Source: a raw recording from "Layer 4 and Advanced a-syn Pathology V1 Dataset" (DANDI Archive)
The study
Alpha-synuclein preformed fibrils, which seed Lewy-like aggregates, were injected into mouse primary visual cortex (V1). Neuronal calcium was then imaged there in vivo, in layer 4 at 3-6 months and in other mice at a more advanced stage.

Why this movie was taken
It is one of many runs collected to follow V1 activity after injection; nobody chose it for what it shows. It is session DG02 of live Scnn1a-Cre:GCaMP8s mouse 1152, 3 months after injection; whether fibrils or control is not stated. DG is read as drifting gratings; stimulus times are not stored. Two-photon imaging of GCaMP8s, mainly in layer 4 excitatory neurons; it brightens when they fire and does not label aggregates. Left: fluorescence, fixed contrast. Right: same field, dF/F above each pixel's 30th percentile in this clip, 0% black to +60% white; fine speckle is noise, embossed edges are tissue motion. Imaged at 10 Hz, 4 raw frames averaged per movie frame (0.4 s), so brief events are blurred in time. The 59.6 s excerpt is raw frames 742-1341 of 1500; clip time 0 is not the run's start. Frames were rigidly aligned and smoothed; bleaching was not corrected. Spatial scale and, for this file, depth are not given; the view may be rotated or mirrored.

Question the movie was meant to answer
Which cells in this field change in calcium signal during a visual stimulation run, when, and how are these changes distributed across cells and time?

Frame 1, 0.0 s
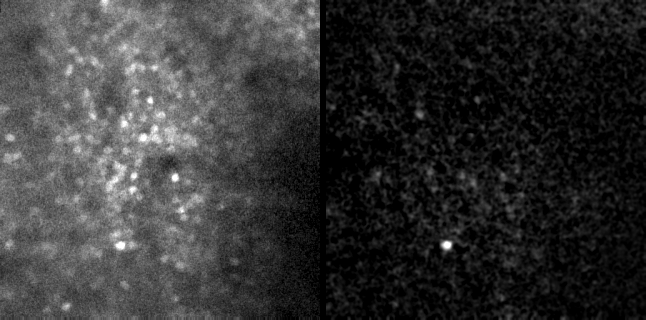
Excitatory neurons of mouse primary visual cortex, mainly in layer 4, appear here as small bright cell bodies set in hazy neuropil, the mesh of their dendrites and axons. In normal cortex these cells receive thalamic input carrying retinal signals, amplify it through local recurrent connections and pass it on, mostly to layer 2/3. Spikes open voltage-gated calcium channels; calcium then binds GCaMP8s, which brightens and fades as the cell clears the calcium. Drifting gratings should recruit cells according to orientation, direction and receptive-field position, so the test is which cells fire, when and how together. Seeded alpha-synuclein could disturb synapses or excitability, but this animal's treatment is unstated and aggregates are unlabelled.

At this moment the population is mostly near its baseline, with activity sparse. One neuron at the lower edge of the dense cell cluster is strongly active, saturating the dF/F scale at or above 60%, while a few others show only weak rises. Many cells bright in raw fluorescence are dark in dF/F, including the bright one beside the dark gap, probably a blood vessel; their brightness therefore reflects resting calcium or indicator level, not a current response. Whether a grating is on is unknown.

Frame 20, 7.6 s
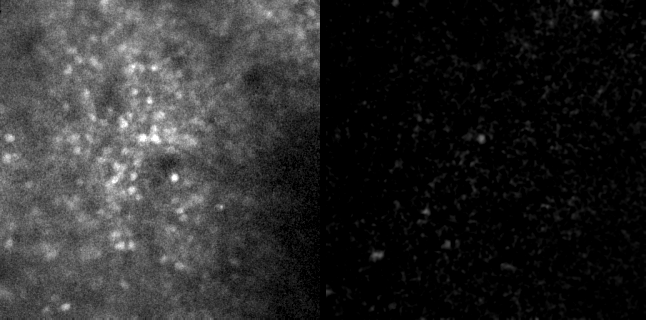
Activity stays sparse and passes between neurons rather than recruiting the field together. The neuron that was strongly active at the start loses nearly half its signal by 0.8 s, stays raised at 2.4 s and is near baseline by 4.0 s, then returns to that same intermediate level near 5.6 and 7.2 s. In mouse V1, GCaMP8s signals halve within a few tenths of a second once a stimulus ends (median 0.14 s, PMC10060165), so this tail probably includes continued firing as well as calcium clearance.

Other cells then take over. At 3.6 s four scattered neurons rise almost together by roughly 20-30%; most fade by about 5.2 s, while one toward the left edge lasts until about 6.0 s. A cell near the dark gap peaks at 5.2 s, and one lower on the left peaks near 6.4 s and is fading by 7.6 s. Active cells are scattered, with quiet cells between them. Different tuning to changing gratings could produce this turnover, but so could spontaneous firing.

From 2.4 to 2.8 s a faint rise covers nearly the whole field, even the dark, cell-poor side. Resting cells do not blur, so movement is not evident; diffuse neuropil calcium or a change in collected light could each explain it.

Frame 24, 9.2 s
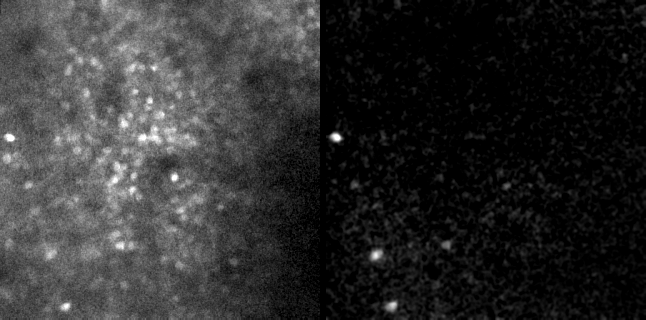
Several widely separated neurons become active almost together, more strongly than the four that rose near 3.6 s, though still only a handful of cells. Between 8.4 and 8.8 s a left-edge neuron jumps from near baseline to the 60% ceiling and stays close to it at 9.2 s, so its true peak is unknown. The same cell brightens in raw fluorescence, with no paired dark edge, which argues for calcium entry during a spike burst rather than motion.

Two neurons nearer the bottom of the field start rising by 8.8 s and are stronger at 9.2 s. GCaMP8s rises well within one movie frame, so this climb suggests continued or increasing firing. Both were already active near 6.4 s; by 8.4 s one had returned to baseline and the other had only partly faded, so both were re-engaged. A fourth cell rises only faintly and weakens.

Most of the dense cluster stays quiet. A shared drive, such as a new grating orientation exciting similarly tuned cells, could explain the coincidence; so could spontaneous activity.

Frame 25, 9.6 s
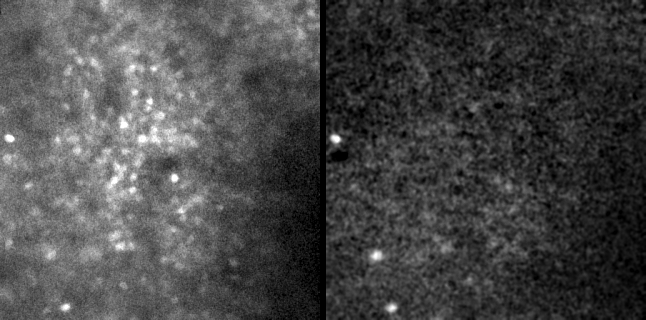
The three recruited neurons stay strongly active, so their firing, or the calcium it left behind, outlasts the 0.4 s since 9.2 s. The left-edge cell and the two nearer the bottom of the field remain near the dF/F ceiling, while the weaker fourth cell barely stands out from its surroundings.

Around them a diffuse rise of roughly 13% appears across almost the whole field within one movie frame, including the cell-poor side, much like the one near 2.8 s. The tissue shifts sideways by only a small fraction of a cell and resting cells keep their sharpness, so a movement in depth is not evident. The haze rises proportionally more than the in-focus cells do, which suits diffuse neuropil calcium, although a change in collected light cannot be excluded. In other mice, V1 neuropil signals are coherent over at least 200 µm and depend on brain state (PMC5519560).

A resting neuron just below the left-edge cell looks dark mainly because its surroundings brighten; it was already below its own baseline at 9.2 s. No new cell clearly joins, so this is not a recruitment of individual cell bodies across the population.

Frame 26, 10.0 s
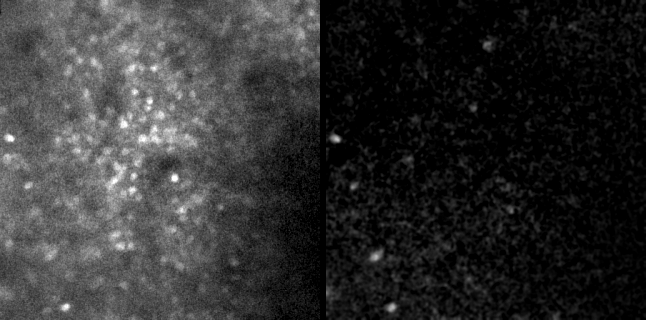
The field-wide rise ends within one movie frame, while the three recruited neurons stay active, which separates the two signals. Most of the surrounding tissue, including the cell-poor side, falls back close to baseline. GCaMP8s can shed more than half its signal in 0.4 s, so a brief neuropil event could end this fast, and so could a change in collected light; the speed alone does not decide between them.

The left-edge cell and the two nearer the bottom of the field remain well above their surroundings but are dimmer. Most of that dimming is the lost field-wide offset: relative to their surroundings the left-edge cell and the bottommost cell hardly change, while only the upper of the two lower cells drops, as slowing firing and calcium clearance would predict. Their persistence after the disturbance supports real spiking.

A few scattered cells show weak rises, including one below the left-edge cell and one near the top. They may be weakly firing or simply easier to see against darker surroundings. The dense cluster remains largely quiet.

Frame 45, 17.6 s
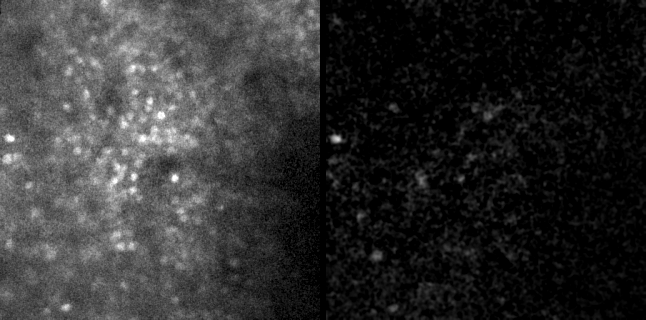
The same few neurons fall quiet together and then fire again, so activity is returning to a small subset rather than moving to entirely new cells. The left-edge neuron and the two nearer the bottom of the field fade until all are near baseline at 12.4 s. The left-edge cell also dims in raw fluorescence, so it was probably clearing calcium during a pause in firing.

They do not restart in lockstep. The bottommost cell is strongest at 13.6 s, whereas the left-edge cell, its neighbour below and the other lower cell are strongest at 15.2 s. By 17.6 s only the left-edge neuron is strongly active again. Two dense-cluster neurons stand out at 13.6 s, but not at 15.2 s.

Partly overlapping tuning to repeated or changing gratings could produce this staggered return, as could spontaneous bursts in connected cells. The faint field-wide rise at 13.6 s, which again includes cell-poor tissue, is not convincing population firing.

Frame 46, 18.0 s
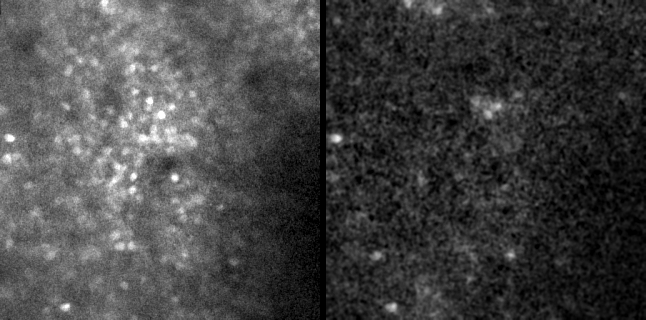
A small group of neighbouring neurons in the upper dense cluster becomes more active together, adding local co-activation to the scattered pattern seen so far. Three cell bodies already weakly raised at 17.6 s strengthen by 18.0 s, with a haze between them that could be active neuropil or out-of-focus cells. At least one of them was also active at 13.6 s, so this is partly a return. Layer 4 neighbours sharing thalamic input and recurrent connections could rise together like this, but one step cannot separate a grating response from spontaneous firing.

The left-edge neuron stays strongly active, and the bottommost cell climbs again while its lower partner remains moderately raised. New rises also appear at the top edge and in one cell below the cluster.

The dim field-wide rise returns, cell-poor side included, at about 10%. Resting cells stay as sharp as before, so movement is not obvious; diffuse neuropil calcium or changed light collection may add to the weaker cell signals. The local group stands well above that background, making real calcium entry likely there.

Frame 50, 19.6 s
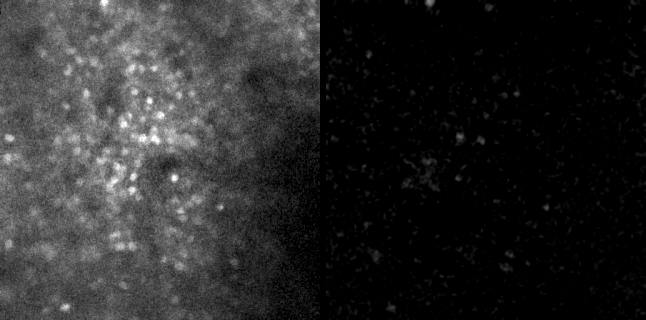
The active set turns over again: the group in the upper dense cluster falls quiet while a different group just below it rises. The upper group is weakening by 18.8 s and quiet by 19.6 s, and the left-edge neuron fades over the same period, as calcium is cleared once firing slows. The bottommost cell starts its decline slightly later.

At 19.2 s two neurons above the dark gap and one beside it stand out, with a diffuse patch to their left that could be local neuropil or out-of-focus cells. A changing grating could hand activity between differently tuned neighbours, though spontaneous firing could do the same.

By 19.6 s nearly the whole field drops to or below baseline, cell-poor side included. As at 10.0 s, a fading neuropil signal or changed light collection could explain this; no blurring accompanies it. The new cells and patch remain faintly visible, and a top-edge cell stays clearly raised, so some activity probably continues beneath that drop.

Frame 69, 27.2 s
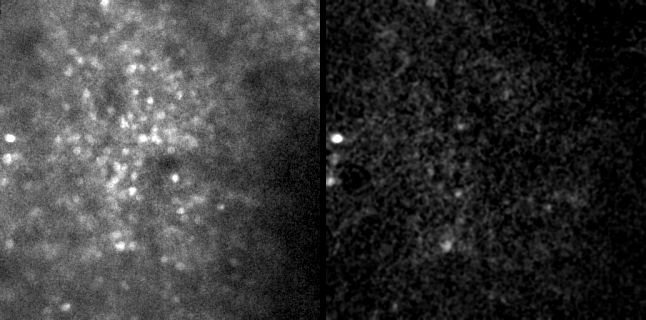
The population fires in two brief, sparse episodes with a quieter stretch between, each recruiting a different mix of cells. From about 21.2 to 22.0 s neurons in the upper and lower dense cluster rise alongside the bottommost cell. The upper cells include one that was active at 13.6 and 18.0 s, so part of that local group is being reused. All are weak or at baseline by 23.2 s, so their bursts were short.

By 27.2 s the left-edge neuron is back at the dF/F ceiling, having been near baseline at 26.0 s, and its raw brightening supports renewed firing. Other cells along the same edge rise with it more weakly. The lower-cluster cell that opened the clip, faintly raised at 22.0 s, is now stronger, while the bottommost cell shows only a weak rise that peaks at 26.8 s. These sometime partners respond with very different strength, as partly different tuning or independent spontaneous bursts would allow.

The diffuse rise at 26.0 s, strongest in the lower field, has no sharp active cells to match, so it is more likely neuropil calcium or an optical effect than firing of cells in focus. A below-baseline patch near the left edge at 27.2 s makes the weaker signals beside it uncertain.

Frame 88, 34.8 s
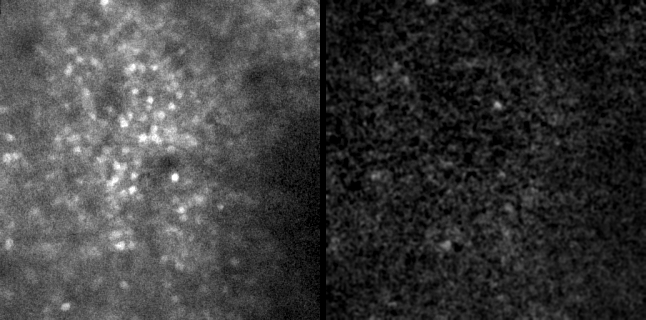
The population settles into a quiet stretch, broken by two small episodes. The left-edge neuron is dimmer by 28.4 s only because the whole field drops; it still stands as far above its surroundings as at 27.2 s. It then declines slowly and is near baseline by 31.2 s. That decline is slower than GCaMP8s clearance alone, so its firing probably tapered rather than stopped.

At 31.2 s modest rises appear in separated cells through the upper and lower dense cluster and low on the left edge. Most are gone by 32.4 s. The lower-cluster cell active at 27.2 s dips to a weak level at 32.0 s, then recovers and stays raised to 34.8 s, which probably takes repeated spikes. Grating drive or spontaneous firing could explain this.

The upper-cluster neuron already active at 22.0 s joins weakly from 32.4 s, peaks near 34.4 s and is past its peak at 34.8 s, so its burst lasts about two seconds. By then a faint field-wide rise is present and the lower cell's neighbour falls relative to its surroundings, so small tissue movement may distort the lower cell's last frames.

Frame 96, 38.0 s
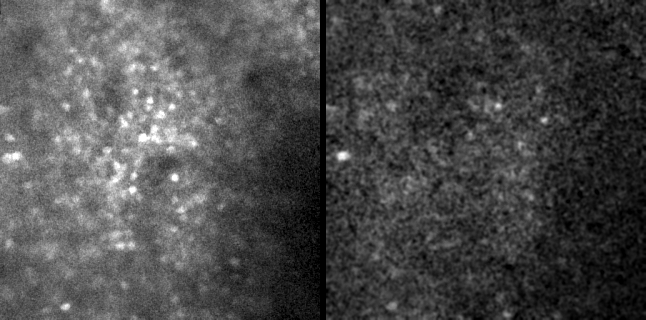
A second left-edge neuron, just below the one active earlier and slightly farther from the edge, enters a strong, sustained burst while most of the population stays quiet. It rises faintly at 35.6 s and is close to the dF/F ceiling by 36.0 s, even though surrounding tissue is near baseline. The upper left-edge neuron stays at or below baseline throughout, so these are separate cells firing at different times. The newcomer's raw brightening and its persistence through field-wide swings support real calcium entry. Staying bright for about 2 s probably requires continued firing, although it looks somewhat weaker by 37.6 s.

Neighbouring layer 4 neurons in mouse V1 can prefer different orientations, so a new grating could recruit one and not the other; separate spontaneous bursts would look the same.

The lower-cluster cell remains weakly raised at 35.2 s, making some real activity there more likely, then fades. The upper-cluster neuron returns at 36.8 s and is about equally clear of its surroundings at 38.0 s, so the broad rise at 38.0 s did not create its signal. A neuron on the cluster's left flank is weakly raised around 36.4-38.0 s.

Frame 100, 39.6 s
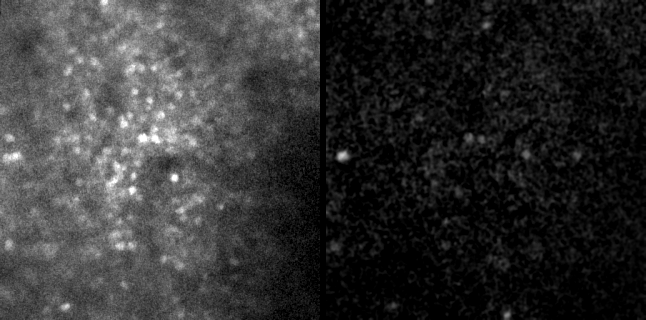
Activity passes from the upper cluster to a small set of neurons around the dark gap, while the lower left-edge neuron keeps firing. The upper-cluster neuron is still visible at 38.4 s but fades by 38.8 s. The bottommost cell, an early participant, peaks at 38.4 s and holds most of that signal to 39.2 s before fading, so it probably fired more than one brief burst.

One neuron just above the gap builds to a peak at 39.2 s, with a diffuse patch to its left; it weakens by 39.6 s as its neighbour becomes visible. Two cells beyond the gap also stay raised, one of them isolated in the cell-poor region. This resembles the set at 19.2 s, as a repeating grating could produce. The field-wide signal again fades afterwards, but less deeply than at 19.6 s and without blurring, so there is no clear sign that movement exposes these cells.

The lower left-edge neuron settles at about two-thirds of its early peak at 38.0-39.2 s and then strengthens slightly. Its roughly 3.6 s of elevation points to prolonged or repeated spiking.

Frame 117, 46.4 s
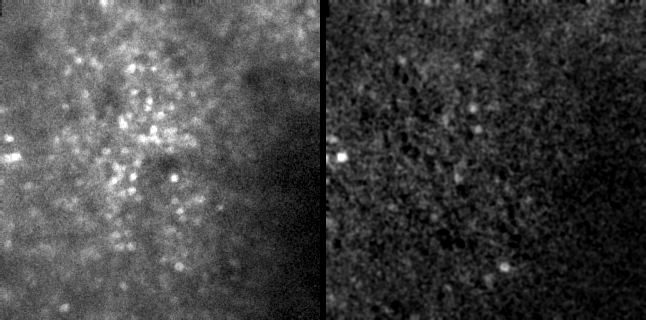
The lower left-edge neuron holds a prolonged activation while other neurons join only briefly. It is raised in every frame from 39.6 to 46.4 s, close to or at the dF/F ceiling by 42.4-44.0 s, so its elevation since 36.0 s now spans about 10 s. GCaMP8s clearance is too fast to explain that without repeated spiking, though short pauses could be missed. Strong drive across several stimuli, spontaneous firing or altered excitability remain possible. Slow focal drift could add to its brightness but not create its abrupt onset.

The neurons just above the dark gap fade by 42.0 s. Isolated cells at the top and bottom edges are raised around 41-42 s, and the neuron in the cell-poor region stays weakly raised; the field is otherwise almost silent. Two neurons higher in the cluster then appear together by 44.0 s and persist at 45.2 s. The lower of them weakens by 46.4 s, while the upper still stands clear of its surroundings. Shared input could produce this. At 46.4 s a lower neuron newly brightens in raw fluorescence too, suggesting firing. The broad rise and adjacent below-baseline spots then point to tissue motion, making weaker signals uncertain.

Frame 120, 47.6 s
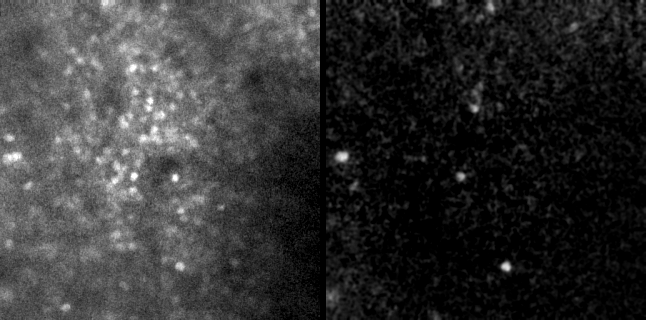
Three widely separated neurons now carry most of the visible activity, with the lower neuron's burst confirmed and a cell beside the dark gap joining. The lower neuron climbs from 46.4 s to near the dF/F ceiling at 46.8-47.2 s, keeping its compact, cell-shaped signal, then dims slightly. Firing therefore probably continued beyond a single brief spike.

The cell beside the gap builds more slowly: a faint smear bordered by a below-baseline spot at 46.4 s becomes a distinct cell body by 47.6 s. Its persistence through the field-wide drop favours calcium entry, although refocusing may contribute. A top-edge cell also rises by 47.2 s.

The lower left-edge neuron remains strong. Its slight dimming at 47.6 s comes from the lost field-wide offset, because it stands no less clear of its surroundings. Of the two upper-cluster neurons, the lower fades, while the other weakens into a crescent and then reappears, so motion makes renewed firing uncertain. This staggered recruitment could reflect different tuning or independent spontaneous bursts.

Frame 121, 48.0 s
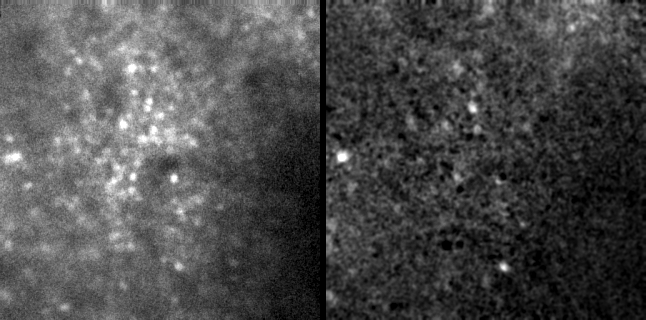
A brief brain movement now disturbs the whole field, while the lower left-edge neuron and the lower neuron remain active through it. Most tissue jumps from near baseline to a faint rise within 0.4 s, cell-poor side included. Resting cells soften in raw fluorescence, and bright-dark pairs flank several of them, including the bright cell at the gap. Synchronous firing would not darken cells this way.

The lower left-edge neuron stays at the dF/F ceiling, extending its elevation since 36.0 s to about 12 s, although the added field-wide rise could hide slower firing. The lower neuron remains strong but stands less clear of its surroundings, so waning firing or a small focal shift are both possible.

The cell beside the gap shrinks to a faint smear above a below-baseline spot. Its apparent recruitment at 47.6 s is therefore less secure than I suggested. One upper-cluster neuron changes from a crescent to a brighter, compact body, with fainter neighbours, but without clear raw brightening its renewed firing remains uncertain.

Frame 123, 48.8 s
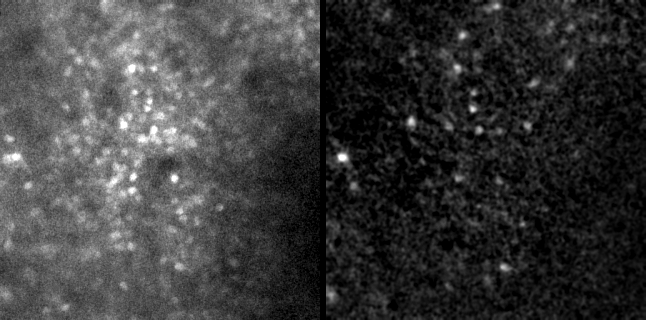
The population now shows its broadest co-activation so far in this clip, with roughly ten scattered neurons raised together, mostly in the upper and dense cluster. By 48.4 s one cell near the top, one on the cluster's left flank and a second upper-cluster cell stand out. They persist at 48.8 s as the field-wide rise ends, and weaker cells appear on the cluster's far side. Compact signals surviving that drop favour calcium entry, and they make the upper-cluster neuron's firing, uncertain at 48.0 s, more likely.

Resting cells also sharpen in raw fluorescence, however, so a shift of focal plane probably inflates the count. A new grating could recruit such a mix; so could arousal accompanying the movement, since locomotion raises visual responses of V1 excitatory neurons, layer 4 included, in other mice (PMC5030095).

The lower left-edge neuron remains near the dF/F ceiling, now for almost 13 s. The lower neuron dims to a moderate level, as expected when its burst wanes and calcium is cleared, although the lost offset contributes.

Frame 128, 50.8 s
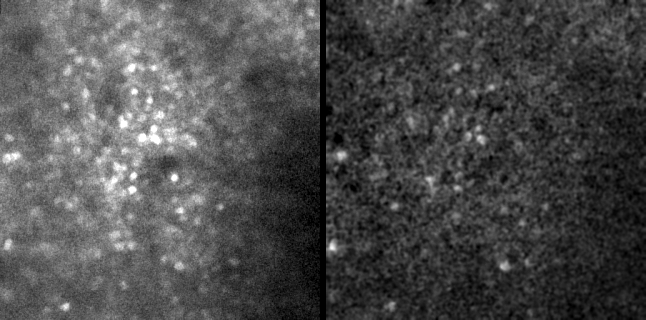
The broad co-activation winds down over about two seconds, and the lower left-edge neuron's long activation finally weakens. The cell on the cluster's left flank and several upper-cluster neurons remain compact through 50.0 s, then fade by 50.4 s. Outlasting GCaMP8s's usual decay suggests they kept spiking rather than each firing one brief burst, which strengthens the case for real recruitment at 48.8 s. One cell below the left flank and, more weakly, one at its outer side join only at 49.2-50.0 s, so recruitment was staggered. Resting cells stay sharper after about 49 s, so the focal plane has probably shifted and the weakest rises remain doubtful.

The lower left-edge neuron leaves the dF/F ceiling by 50.4 s and stays dimmer at 50.8 s, even as the field-wide signal rises. Its firing is therefore probably slowing after nearly 15 s of elevation, though the focal shift could contribute.

At 50.8 s a different set stands out: a pair just above the dark gap, a cell low on the left edge and the lower neuron, which had nearly faded. The left-edge newcomer and the pair also brighten in raw fluorescence. The field-wide rise adds to all of them, but the tissue is steady and sharp at that moment, so this handover is probably real.

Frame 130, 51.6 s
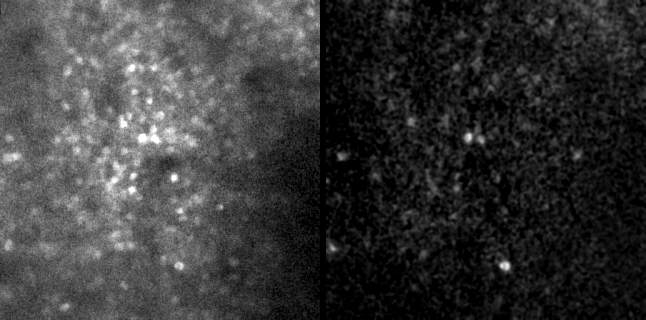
The handover becomes more convincing: the lower neuron and the pair just above the dark gap stay active as the field-wide signal falls back toward baseline. The lower neuron climbs close to the dF/F ceiling by 51.2 s, remains strong at 51.6 s and brightens in raw fluorescence, so a second burst after its 46.4 s episode is likely.

The pair does not act as a unit. Its right-hand member peaks at 51.2 s and then dims as its partner strengthens, with a third cell just above them fading. Neighbours firing in sequence could reflect different tuning or independent spikes, though a small focal shift could also trade brightness between them.

The lower left-edge neuron keeps weakening, consistent with slowing firing and calcium clearance, although the lost offset contributes. The cell low on the left edge keeps about three-quarters of its peak at 51.6 s, so it fired for longer than one brief spike. The isolated neuron in the cell-poor region, weakly raised on and off since 38.4 s, reaches its strongest signal at 51.2 s and is already dimmer at 51.6 s.

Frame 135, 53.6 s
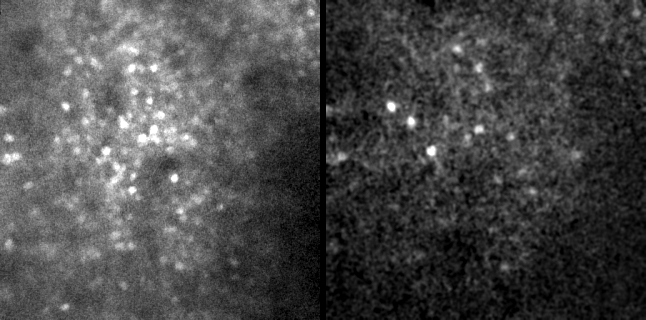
Activity passes from the lower neuron and the pair above the dark gap to three neurons on the cluster's left flank, which join in sequence. Between 52.4 and 52.8 s the outermost jumps from near baseline to a rise of about 50%, close to the dF/F ceiling. Its inner neighbour, part of the 48.8 s group and never fully quiet since, strengthens at 52.8 s and more by 53.2 s. A third, weaker until then, jumps at 53.6 s. The first and third also brighten clearly in raw fluorescence and start before or apart from most neighbours, so spike bursts explain them better than a focal shift. Shared grating drive with different response timing is possible, as are spontaneous bursts; three cells are too few to show spreading excitation.

The lower neuron fades over about 1.5 s, consistent with slowing firing and calcium clearance, while the pair dims. By 53.6 s the cell just above the pair strengthens and weaker cells appear in the upper cluster, but a broad rise accompanies them, so their recruitment is less secure. The lower left-edge neuron falls to about 20% at 52.4-52.8 s without reaching its level before 36 s, so its long activation has weakened but not clearly ended.

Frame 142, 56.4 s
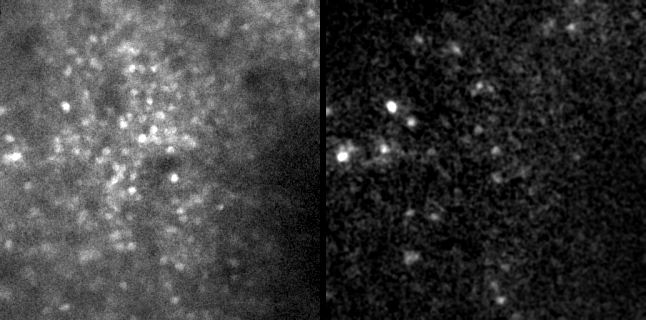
Activity broadens again, with about fourteen neurons raised together by 56.0 s and the strongest in a group spanning the left edge and the cluster's left flank. This exceeds the roughly ten cells at 48.8 s, although the sharper focus since about 49 s may help weak cells to show. The outermost flank neuron stays at the dF/F ceiling, so its elevation has lasted over 3.5 s and probably reflects repeated spiking. Its inner neighbour holds until 56.0 s, then dims, while the third fades mostly by 55.2 s, as expected after a shorter burst. They started close together but did not stop together, which argues against one movement producing all three signals.

The lower left-edge neuron strengthens again, climbing from 54.0 s to the ceiling by 55.2 s and brightening in raw fluorescence, so its weaker signal at 52-53 s was a dip within a longer activation. Between it and the flank, one cell peaks around 54.8-55.6 s and fades as a second just below it rises, so an elongated patch becomes one compact cell.

These signals outlast the field-wide fall after 55.2 s, favouring calcium entry. The cells above the dark gap fade, and the weakest scattered ones remain uncertain. Shared grating drive or local recurrent excitation could engage this group.

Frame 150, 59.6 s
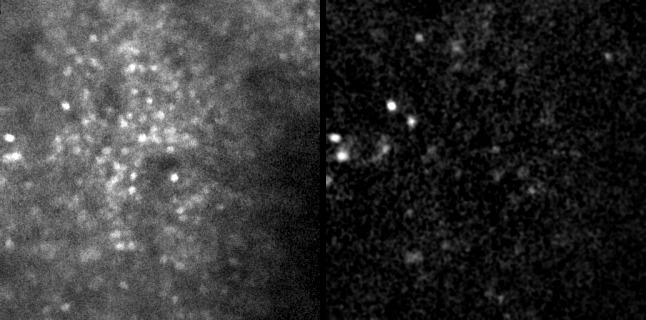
The broad co-activation thins to a few persistent neurons at the left edge and the cluster's left flank, and the upper left-edge neuron, active in the first half of the clip, fires again. It is quiet at 57.6 s, only just rising at 58.0 s and clear by 58.4 s, and it reaches the dF/F ceiling by 59.2 s. Its matching raw brightening and survival through the field-wide fall at 59.6 s support a spike burst. For the first time both it and its lower neighbour are strongly active together.

The outermost flank neuron has now been elevated for almost 7 s, so repeated spiking is likely. Its inner neighbour also stays raised; its dimming at 56.4 s was therefore not the end of its response. A neuron near the top of the field climbs to about 50% by 57.2-58.0 s and is fading at 59.6 s, and one in the lower left of the cluster stays raised for about 3 s before fading by 59.2 s. The lower-cluster neuron that opened the clip flickers up at 59.2 s.

Shared tuning or local recurrent excitation could sustain this group, but staggered onsets argue against one synchronous drive. Over the clip, mostly sparse and changing subsets fire, a few for many seconds; without stimulus times or treatment identity, neither grating responses nor alpha-synuclein effects can be assigned.

